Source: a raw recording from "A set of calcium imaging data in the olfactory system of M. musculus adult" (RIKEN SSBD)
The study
In vivo two-photon GCaMP imaging of sensory neurons, their axon terminals in glomeruli, and mitral/tufted cells, comparing activity during nasal airflow and during odors at several dilutions.

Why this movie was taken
It is one trial of a concentration series that includes octylamine, 'Pna' and blank trials. Here the odor is 'Pna' (probably phenethylamine) at 1:2700; name and dilution are inferred from the file label. The mouse is living and tracheotomized, with artificial sniffing, one cycle per 0.6 s (inferred). GCaMP3 is in mitral/tufted cells, probably their dendrites in glomeruli (inferred). Both panels show the same 509 x 24 µm strip, 0.66 µm per pixel. Top: fluorescence in gray, fixed contrast, lightly smoothed. Bottom: dF/F against the 48-53 s mean, blurred by 4 µm; black no change, red +30%, yellow +80%, white +150% or more, blue -25%, cyan -50%. 207 frames, 0.106 s apart, each the mean of 3 scans, cover 48.0 to 69.8 s of a 73 s recording. Stimulus times were not recorded; odor onset near 55 s is inferred. There is no motion or bleaching correction, and detector offset is not subtracted.

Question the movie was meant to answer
Does fluorescence along the strip change around the presumed odor period or with the sniff cycle, and if so where, when and in which direction?

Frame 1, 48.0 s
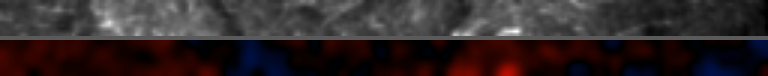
The strip crosses the olfactory bulb's input layer, where mitral and tufted cells probably spread their GCaMP3-filled dendritic tufts inside glomeruli. Each glomerulus normally collects axons from sensory neurons that share one odorant receptor. Their glutamate depolarizes the tufts, calcium enters and GCaMP3 brightens, while periglomerular and granule cells feed inhibition back, so an odor can excite some glomeruli and suppress others. In other work, the olfactory system also responds to nasal airflow itself (PMC12506969), so artificial sniffing alone can pace this circuit. The trial asks what a dilute amine, probably phenethylamine, adds to that rhythm; phenethylamine is known to drive glomeruli of trace amine-associated receptors very sensitively (PMC6056506).

The cells are now in the presumed pre-odor period, with air moving but probably no odor. Patches of textured, moderately bright neuropil, plausibly glomerular tufts, are separated by darker gaps that may be vessels or glomerular borders. Calcium sits close to its baseline mean: most of the strip is a few percent above it, a few patches are slightly below, and one small spot beside the brightest processes is up to about 23% above. That spot could be spontaneous or sniff-driven activity, but a small tissue shift at such a sharp bright edge would look similar, and one frame cannot separate these.

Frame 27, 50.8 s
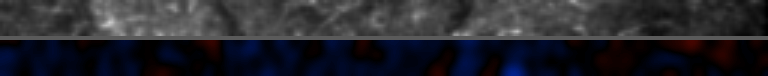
The tufts already follow the artificial sniff before any odor. The broad bright patch rises and falls every 0.6 s, peaking near 48.5, 49.1, 49.7, 50.3 and 50.9 s at about 7–8% above baseline and dropping to about 7–10% below in between. The patch across the oblique dark gap swings with it, by about 5% each way. Air moving through the nose, acting on sensory neurons, could release a little glutamate on each cycle. The period is the pump's, and because the mouse breathes through its trachea, breathing need not follow it; tissue moving with the pump remains possible.

The patch with the brightest processes takes part much less, by about 2–3%, and drifts slowly instead: it is slightly raised at 49.4 s, while its neighbours are in a trough, and slightly below baseline by 50.3 s. The near-end patch and the dim far tissue show little rhythm. Different glomeruli therefore seem to receive different amounts of airflow drive.

The hot spot beside the brightest processes was not sustained activity: it is now about 10% below baseline. The surrounding tuft fell slightly over the same time and sideways movement stayed under about 0.5 µm, so a slow change in activity or depth is as likely as sideways displacement.

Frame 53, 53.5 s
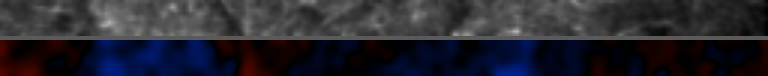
The broad patch and its partner keep being driven together on every sniff, still before the presumed odor. The broad patch peaks near 51.0, 51.5, 52.1, 52.7 and 53.3 s, at about 12, 9, 9, 7 and 4% above baseline, and sinks to about 4–9% below in between. The partner follows at most of these peaks, reaching about 8% at 52.1 s and 7% at 53.3 s. A regular 0.6 s volley of airflow-driven sensory input, with calcium cleared after each, would fit. The gap between the patches swings by only about 3% and the tissue around the brightest processes scarcely changes, so a uniform brightness change is unlikely; pump-linked tissue movement could still contribute.

The coupling is not perfect. At 53.5 s the broad patch is already about 7% below baseline while its partner is still near it, as if the partner's input or calcium clearance lags slightly. The near-end patch shows little of this rhythm but rises slowly twice, to about 7% at 51.6 s and 9% at 53.3 s, which may be spontaneous input.

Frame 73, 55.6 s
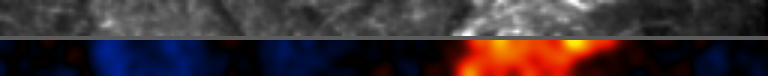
One glomerulus has very probably begun to respond to the odor. Calcium in the patch with the brightest processes sits about 5% below baseline until 55.4 s, turns up at 55.5 s and reaches roughly 30–55% above baseline by 55.6 s, with small areas higher still. Fine processes and the diffuse neuropil between them brighten together without shifting, so tissue movement is unlikely. The rise fills roughly 70–100 µm, a plausible glomerular width, and stops at the dark gap on one side and the oblique tissue border on the other. Sensory axons sharing a receptor for this amine, possibly a trace amine-associated receptor, could have released glutamate together onto mitral/tufted dendrites there. The timing fits the presumed onset near 55 s, but cannot give a latency.

The other patches do not join in. The broad patch keeps its 0.6 s rhythm, but its peaks shrink from about 10% at 53.9 s to 4% at 54.5 s and 1% at 55.1 s, and it is in a trough about 12% below baseline at 55.4–55.5 s, just as the responder switches on. That trough is only slightly deeper than earlier ones, so it is not yet evidence of odor-evoked lateral inhibition.

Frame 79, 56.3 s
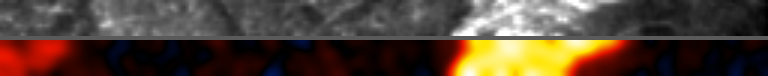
The responding glomerulus is driven a second time, and the new calcium adds to what remains of the first. Its tufts climb to roughly 50–85% above baseline by 55.7 s, sag slightly through 55.9–56.0 s, then step up from 56.1 s to roughly 80–125% by 56.3 s, within the same borders. The two rises are about 0.6 s apart, the period at which the neighbouring patches were already cycling before the odor. Each inhalation therefore probably delivers a fresh volley of sensory glutamate before calcium and slow GCaMP3 have recovered.

The near-end patch probably joins weakly: it rises at 55.7 s, stays above baseline and reaches about 15–30% at 56.3 s. It may be a second glomerulus with lower affinity for this amine.

The broad patch misses most of one sniff. Its peak at 55.7 s reaches only about 4% below baseline, where pre-odor peaks were usually several percent above, and it then drops to about 12–14% below at 56.0–56.1 s before returning to baseline at 56.3 s. Its partner dips less, to about 7% below. A similar initial dip occurs in three other odor trials of this series but not in a blank trial, so brief odor-linked suppression is plausible, through inhibition or reduced sensory drive.

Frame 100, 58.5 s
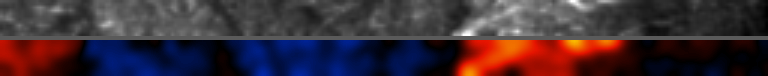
The responding glomerulus is past its peak, but each sniff still interrupts its decline. Averaged over its area, its tufts rebound at about 56.9, 57.4 and 58.1 s, to roughly 95, 70 and 65% above baseline, and fall to about 70, 55, 35 and 30% in the troughs between and after them. Both peaks and troughs step downward every 0.6 s. This rhythm swings through roughly 30% of baseline, against about 6% in the same tissue before odor, while the neighbouring patches swing no more than before; new sensory glutamate on each inhalation explains that better than movement. Weaker volleys could reflect sensory adaptation or inhibition from periglomerular cells. Diffuse neuropil loses more of its signal than some edge processes, perhaps because dendrites clear calcium differently.

The near-end patch follows the same cycle, between about 16–20% in troughs and 26–33% at peaks. Part of this may not be odor: in a blank trial it also rises at this stage, though only to about 10% averaged over a sniff.

The broad patch and its partner have recovered their rhythm. The broad patch swings from about 5–7% above baseline to 7–9% below, so the initial dip was not lasting inhibition. One thin process beside the oblique gap brightens with several sniffs, most at 57.0 s, to about 35% at its brightest point.

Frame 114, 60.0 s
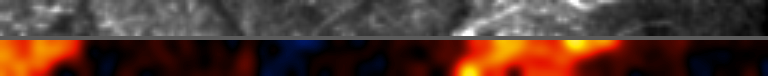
The two responding glomeruli now follow different time courses. The near-end patch is still gaining calcium: its sniff peaks climb from about 31% above baseline at 58.8 s to 40% at 59.4 s and 46% at 60.0 s, with troughs near 20–23% between, so its earlier easing was one phase of the cycle. The patch with the brightest processes has stopped falling fast. Its tufts swing between about 45–50% at 58.7, 59.3 and 59.9 s and 23–25% at 59.0 and 59.6 s, around a mean that eases only slightly. Odor drive therefore probably continues. In other work, glutamate released onto mitral/tufted dendrites over successive inhalations adapts in some glomeruli and builds up in others, even for one odor (PMC8059884), which could explain the divergence without inhibition.

The broad patch keeps cycling from just above baseline to about 10% below, and its partner runs slightly lower, around 4% below on average. Both are in step with the main responder, which weakens simple lateral inhibition and favours shared sniff drive. The thin process beside the gap brightens weakly again at 58.7 and 60.0 s, so its flash was not unique.

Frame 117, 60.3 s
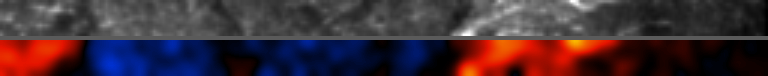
Mitral/tufted tufts along most of the strip lose calcium signal together, probably the falling phase of one artificial sniff. The decline is stepwise over about 0.2–0.3 s, half the cycle. Averaged over each patch, the near-end responder falls from about 46% to 27% above baseline, and the main responder from about 43% to 24%, its lowest point coming about one frame earlier. Both stay well raised, so this is a dip on a continuing response, not its end. Between volleys of sensory glutamate, calcium would be cleared and GCaMP3 would fade.

The broad patch goes from slightly above baseline to about 12% below it, and its partner from baseline to about 6–8% below. Because the baseline averages over many sniffs, a trough below it does not require inhibition, though sniff-timed inhibition could deepen it.

Structures hold their lateral positions. The main and near-end responders now swing several times more than they did before odor, while the broad patch does not, so a shared focus movement cannot account for their rhythm; it could still add to the smaller swings elsewhere.

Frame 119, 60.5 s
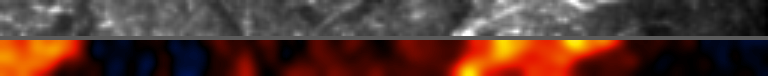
The mitral/tufted tufts regain calcium signal together, probably driven by the next artificial sniff while odor is still present. The rebound takes about 0.2 s after the 0.3 s fall, so trough and recovery together fit one 0.6 s cycle. Averaged over each patch, the main responder climbs from about 27% to 42% above baseline, mostly by 60.4 s, while the near-end responder makes most of its gain afterwards, from about 28% to nearly 50%. New sensory glutamate would be adding to calcium left from earlier volleys.

The partner patch crosses to slightly above baseline by 60.4 s and reaches about 7%, while the broad patch only nears baseline at 60.5 s. This lag could reflect different sniff phases, but it is only about one frame. Such quick recovery again argues against sustained inhibition.

The thin process beside the oblique gap also brightens again, to about 20%. Fine oblique processes in both non-responding patches become more distinct, but in the broad patch detail strengthens along with its surroundings, with no blur measurable across the sniff, so shared drive explains the rebound better than a focus change does.

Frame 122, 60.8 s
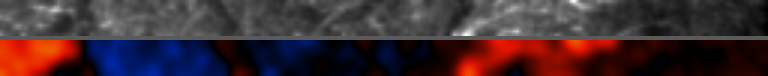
The mitral/tufted tufts enter another trough, 0.5–0.6 s after the last, as expected if the 0.6 s artificial sniff drives them. Averaged over each patch, the main responder starts falling by 60.6 s and drops from about 42% to 18% above baseline, while the near-end responder holds near 47% until 60.6 s and then eases to about 34%. It also lagged on the previous rise, so its sensory input may arrive slightly later or its calcium may clear more slowly. Within the main responder, part of the diffuse neuropil is back near baseline, but the brightest processes stay raised.

The broad patch falls mostly after 60.6 s, to about 10% below baseline, and its partner slips from about 7% above baseline to slightly below. These troughs are no deeper than those before odor, so they do not show sniff-timed inhibition. The dim tissue beyond the main responder barely changes, so uniform dimming is unlikely.

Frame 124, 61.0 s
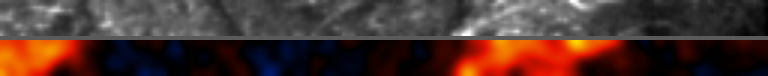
The mitral/tufted tufts are refilling with calcium after the 60.8 s trough, on the next artificial sniff; this second rebound, about 0.6 s after the last, further supports sniff-paced odor drive. The main responder edges up by 60.9 s, then climbs from about 18% to 35% above baseline on average, with its brightest parts above 50%. Its diffuse neuropil, partly at baseline in the trough, regains signal along with the brightest processes, as expected if a new volley of sensory glutamate reaches the whole tuft.

The near-end responder rises over the same frames, from about 34% to 45%. Any lag behind the main responder is shorter than one frame here; over the whole odor period it averages about half a frame, so a small difference in input timing or calcium clearance remains likely.

The broad patch recovers mostly after 60.9 s, to just below baseline, again too quickly for sustained inhibition. Its partner stays within a few percent of baseline. The dim tissue beyond the main responder does not brighten, which argues against uniform brightening.

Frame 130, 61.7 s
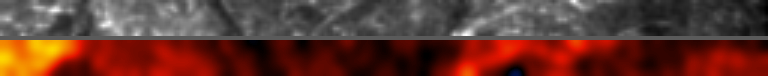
The stimulus is probably ending, and the far-end dim tissue flickers as it does. This tissue stays within about 2% of baseline, then rises at 61.4 s to about 13% on average, up to 20% locally, by 61.5–61.6 s and eases slightly by 61.7 s. It starts while the other patches are in their trough, so shared brightening cannot explain it. In a blank trial of the same series the same tissue brightens briefly, by about 4%, near 55.0 and 60.9 s, six seconds apart, and it brightens near 61.1–61.6 s in three other odor trials. The rise therefore probably marks the odor valve switching, with a puff of air or a small tissue movement, rather than late recruitment by odor.

Elsewhere the sniff cycle continues: tufts peak near 61.1 s, bottom at 61.4 s, then diverge. The near-end responder rebounds from about 40% to 58% above baseline. The main responder falls from about 39% to 18% and does not rebound, with one small spot below baseline, as expected if it received no further odor volley. The broad patch swings from about 6% below baseline to 19% above, twice its usual pre-odor peak, and its partner reaches only about 6%.

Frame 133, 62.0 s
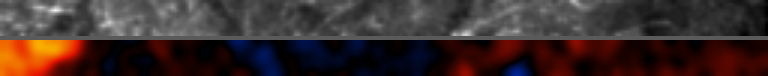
The main responder is losing its odor drive. Its tufts fall steadily from about 20% above baseline on average to 5%, with its brightest processes staying highest, and no sniff interrupts the decline. Clearance of leftover calcium after the last odor volley would look like this; adaptation or local inhibition could add to it. The near-end responder instead climbs to about 61% by 61.8 s and has only eased to about 47%. Slower clearance or slower input there would let it outlast the main responder even if odor ended for both.

The broad patch returns from about 19% above baseline to about 2%, so its rise was brief, as expected between sniffs; yet this trough lies about 10% higher than its pre-odor troughs, so calcium there may be raised overall. Its partner slips to about 2% below baseline. The deepest dip there follows the slanted edge of the dark gap, which suggests slight tissue displacement: the whole strip has by now drifted sideways by about 0.5 µm. The far-end tissue eases to about 5%, as expected for a brief transient.

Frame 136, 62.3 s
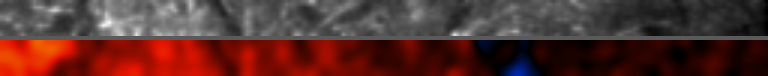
The broad patch and its partner are driven together again, while the strongest odor responder runs down. From 62.1 s the broad patch's tufts climb in two frames from about 4% to 23% above baseline, well beyond their pre-odor peaks of about 8–12%, and the partner goes from baseline to about 13% above. The broad patch's previous rise was about 0.6 s earlier, so sniff-timed sensory input is likely. Its larger size fits release from inhibition as odor drive fades, or weak late excitation. The broad patch also brightens near this time in three other odor trials of this series but not in a blank trial, so it belongs to the odor's end rather than to airflow alone.

The main responder does not join this sniff. Its tuft is back at baseline on average, and the small spot stays about 15% below. The near-end responder eases from about 47% to 35%, and the far-end tissue is near 4%. Odor has therefore probably ended. These opposite changes rule out uniform brightening, but not a tilt in focus along the strip.

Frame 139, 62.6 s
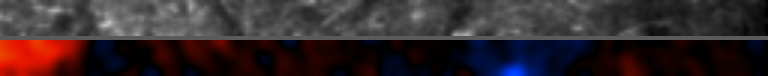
The broad patch and its partner lose their shared calcium rise within about 0.3 s, as expected between sniffs. The broad patch falls step by step from about 23% above baseline to 2%, and the partner from about 13% to 2%. This trough comes about 0.6 s after the last, so a short, sniff-timed volley followed by calcium clearance explains most of the rise. Its floor, however, sits at or above baseline, whereas pre-odor troughs lay about 8–10% below in the broad patch, so a slower excitation probably lies underneath the cycle.

The main responder has settled about 5% below baseline, with its spot deepening to roughly 25% below. The tuft lay equally low just before it responded, so this is a return to its earlier level rather than an undershoot, and post-odor inhibition is not shown. Slight tissue displacement could explain the spot.

The near-end responder resists the shared fall, easing only from about 35% to 29% above baseline. Continuing weak input or slow calcium clearance would explain that. The far-end tissue is back within a few percent of baseline, so its rise was brief.

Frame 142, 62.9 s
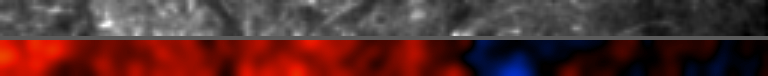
The broad patch and its partner are driven by a third successive sniff volley, their peaks about 0.6 s apart. This time the partner's mitral/tufted tufts rise slightly ahead: they brighten first beside the oblique gap at 62.7 s and reach about 18% above baseline by 62.9 s, up to about 25% in places and more than on the last cycle. The broad patch reaches the same 18%, less than its previous 23%. The partner's excitation is therefore still growing as the broad patch's wanes. Release from inhibition after the odor, or late excitation passed on within the bulb, could explain both. Structures hold their positions, but a small focus change remains possible.

The rise stops at the dark border of the main responder, which stays about 5% below baseline, its spot about 17–20% below. That glomerulus also scarcely joined the pre-odor sniff rhythm, so its sensory input may simply respond little to airflow; its silence need not mean active inhibition. The near-end responder holds near 26–29% with almost no rebound on this sniff, consistent with fading odor drive and slow calcium clearance.

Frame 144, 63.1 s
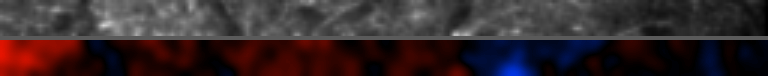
The broad patch and its partner lose the third volley's calcium signal within about 0.2 s, as expected once a sniff's sensory glutamate release ends. The broad patch's tufts drop from about 18% above baseline to 3%, and the partner's from about 18% to 6%, with both patches falling at each step. This is fast but plausible: GCaMP3 releases calcium with a half-time of roughly 0.13 s at body temperature in the test tube (PMC4630588), provided calcium is cleared quickly and the resting level between sniffs lies below the averaged baseline, as the pre-odor troughs suggest. Bright spots in both patches dim without shifting sideways; such spots dim along with their surroundings across the sniff, so their softening is weak evidence for a focus change.

The near-end responder eases from about 28% to 19% above baseline, consistent with a slowly decaying odor response. The main responder stays about 6% below baseline and the persistent spot about 20% below, close to where they lay between sniffs a moment ago, so post-odor inhibition is not needed to explain them.

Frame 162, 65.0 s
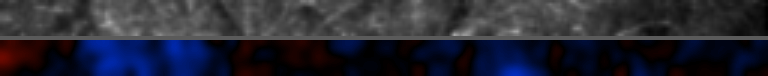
The partner patch and, more weakly, the broad patch keep cycling after the odor response has largely faded, so airflow rather than odor probably paces them now. The partner's mitral/tufted tufts peak at about 63.5, 64.1 and 64.7 s, near 11, 15 and 15% above baseline, and return close to baseline between. Averaged over each sniff they stay about 6–8% raised, which a blank trial does not show at this stage, so a slow after-effect of the odor probably persists beneath the rhythm. The broad patch sinks with each cycle, its peaks shrinking from about 13 to 8 to 3% and its troughs deepening from about 4 to 11% below baseline. Separate sensory drive or local inhibition could explain the divergence.

The near-end responder still answers each sniff while it decays: it rebounds from about 16% to 31% above baseline at 63.5 s, then to 20% and 13%, and ends near 4%. Residual odor clearing from the nose over several sniffs, together with slow calcium clearance, would fit. In the main responder most of the tuft reaches baseline at the 64.1 and 64.7 s peaks and sits about 5% below it between them, and its spot lies 6–21% below, so lasting post-odor inhibition is unlikely.

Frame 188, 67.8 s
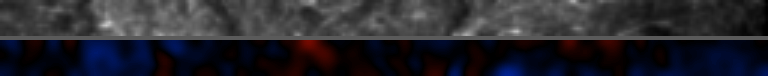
The near-end responder finally loses its raised calcium, after one more rebound. Its mitral/tufted tufts climb from about 4% above baseline to roughly 20% at 65.6 s, then return to baseline by 66.1 s and stay there. A residual odor trace or airflow-driven input probably still reached this glomerulus; the rise comes as the broad patch falls, so the two are not sharing one movement.

The partner patch keeps the sniff rhythm, with peaks of about 14% at 65.3 s, 8% at 65.9 s, 9% at 66.4 s and 3% at 67.0 and 67.6 s, and troughs within a few percent of baseline. Its raised average has faded by about 67 s. The broad patch cycles in step but lower, from about 4% above baseline at 65.3 s to troughs about 10–14% below, with later peaks no higher than baseline. A blank trial drifts downward too, though by less, so slow bleaching or drift probably explains part of this sinking and lasting inhibition is not needed.

Most of the main responder stays about 5% below baseline, as before the odor; its persistent spot weakens from about 22% to 10% below by 67.8 s.

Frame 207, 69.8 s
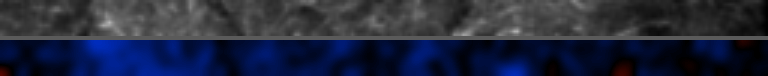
The odor response is over in both responding glomeruli, and what remains is the airflow-paced rhythm present before the odor. The broad patch falls to about 15% below baseline at 68.0 and 68.6 s, 14% at 69.2 s and 11% at 69.8 s, and returns to about 1% below at 68.3 s, baseline at 68.9 s and 3% above at 69.5 s. These swings keep the 0.6 s period and the timing they had at the start, so the pump, not breathing, sets them. The partner follows less strongly, from about 7% below to 6% above. The broad patch's average now lies about 8% below baseline, and a blank trial ends similarly low, so slow drift or bleaching rather than lasting inhibition probably explains that offset. Its bright edge processes look crisper at the peaks, but they brighten along with the surrounding neuropil, so focus need not be involved.

The near-end responder stays about 3–4% below baseline and takes little part in the rhythm. Most of the main responder remains near or slightly below baseline, while its spot varies between about 6 and 23% below even as the surrounding tuft recovers, which favours local displacement over inhibition of the whole glomerulus.

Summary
Sensory axons sharing a receptor normally converge on one glomerulus, where glutamate raises calcium in mitral/tufted dendrites and local interneurons feed back inhibition. Before the presumed odor, the broad patch and its partner already rose and fell every 0.6 s, by about 9% and 5% each way, while the later responders swung only 2–3%. From 55.5 s the patch with the brightest processes, probably one glomerulus, began a strong response that reached roughly 80–125% above baseline by 56.3 s. It then ran down with a rebound on every sniff, swinging between about 25 and 50% near 59–60 s, and was back at its pre-odor level by 62.6 s. The near-end glomerulus joined weakly from 55.7 s, peaked near 60% at 61.8 s and returned to baseline by about 66 s. Adapting and facilitating sensory input (both known in other work, PMC8059884), differing affinity or local inhibition could explain the divergence. The broad patch dipped briefly as the odor response began; it and its partner were excited for several seconds after the odor probably ended near 61.4 s, always on top of the sniff rhythm.

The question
The movie answers most of it. Fluorescence rises in two restricted patches after the presumed onset: 58.5 and 61.0 s show both raised against 48.0 s, 62.6 s shows only the near-end patch still raised, and 69.8 s shows neither. A blank trial lacks the main response and shows only a weak near-end rise of about 10%, and three other odor trials repeat both responses, so an odor cause is well supported; exact latency and offset remain inferred. Sniff coupling is clear: the 0.6 s rhythm keeps its timing from start to end, including before odor and in the blank trial. Odor enlarges it about fivefold in the main responder and two- to threefold at the near end, but not in the broad patch or its partner, so that part is neural. How much of the smaller odor-free swing is neural is unresolved, though the broad patch shows no measurable blur across the sniff. Decreases are small. Only the broad patch's dip of about 9% over the first sniff is repeated in the other odor trials and absent from the blank; the late sinking is largely shared with the blank and is probably drift or bleaching.

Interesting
1. The two responders follow opposite courses, one early and declining, the other slowly building and outlasting it. The same order recurs in another trial of this odor and in two octylamine trials, so neither patch is specific to one amine. I am confident of the difference, not its cause. Test: image sensory terminals and mitral/tufted tufts across dilutions, with inhibition blocked locally.

2. The broad patch dips at odor onset and swings well above baseline from 61.7 to 62.9 s, as the main responder runs down, with its partner following and staying raised to about 66 s. All four odor trials examined show the onset dip and brightening of the broad patch near the odor's end; the blank shows neither. Release from inhibition or late excitation could explain the rebound; confidence is moderate that it is odor-linked, low on mechanism. Test: image glutamate release and calcium together at odor offset, with a calcium-insensitive second fluorophore.

3. Within the main responder, diffuse neuropil falls faster than some bright edge processes (58.5 and 60.8 s). Dendritic compartments or different mitral and tufted cells might clear calcium differently; confidence is low, since detector offset and local displacement distort fractional changes. Test: sparse, cell-type-specific GCaMP with fast volumetric imaging.

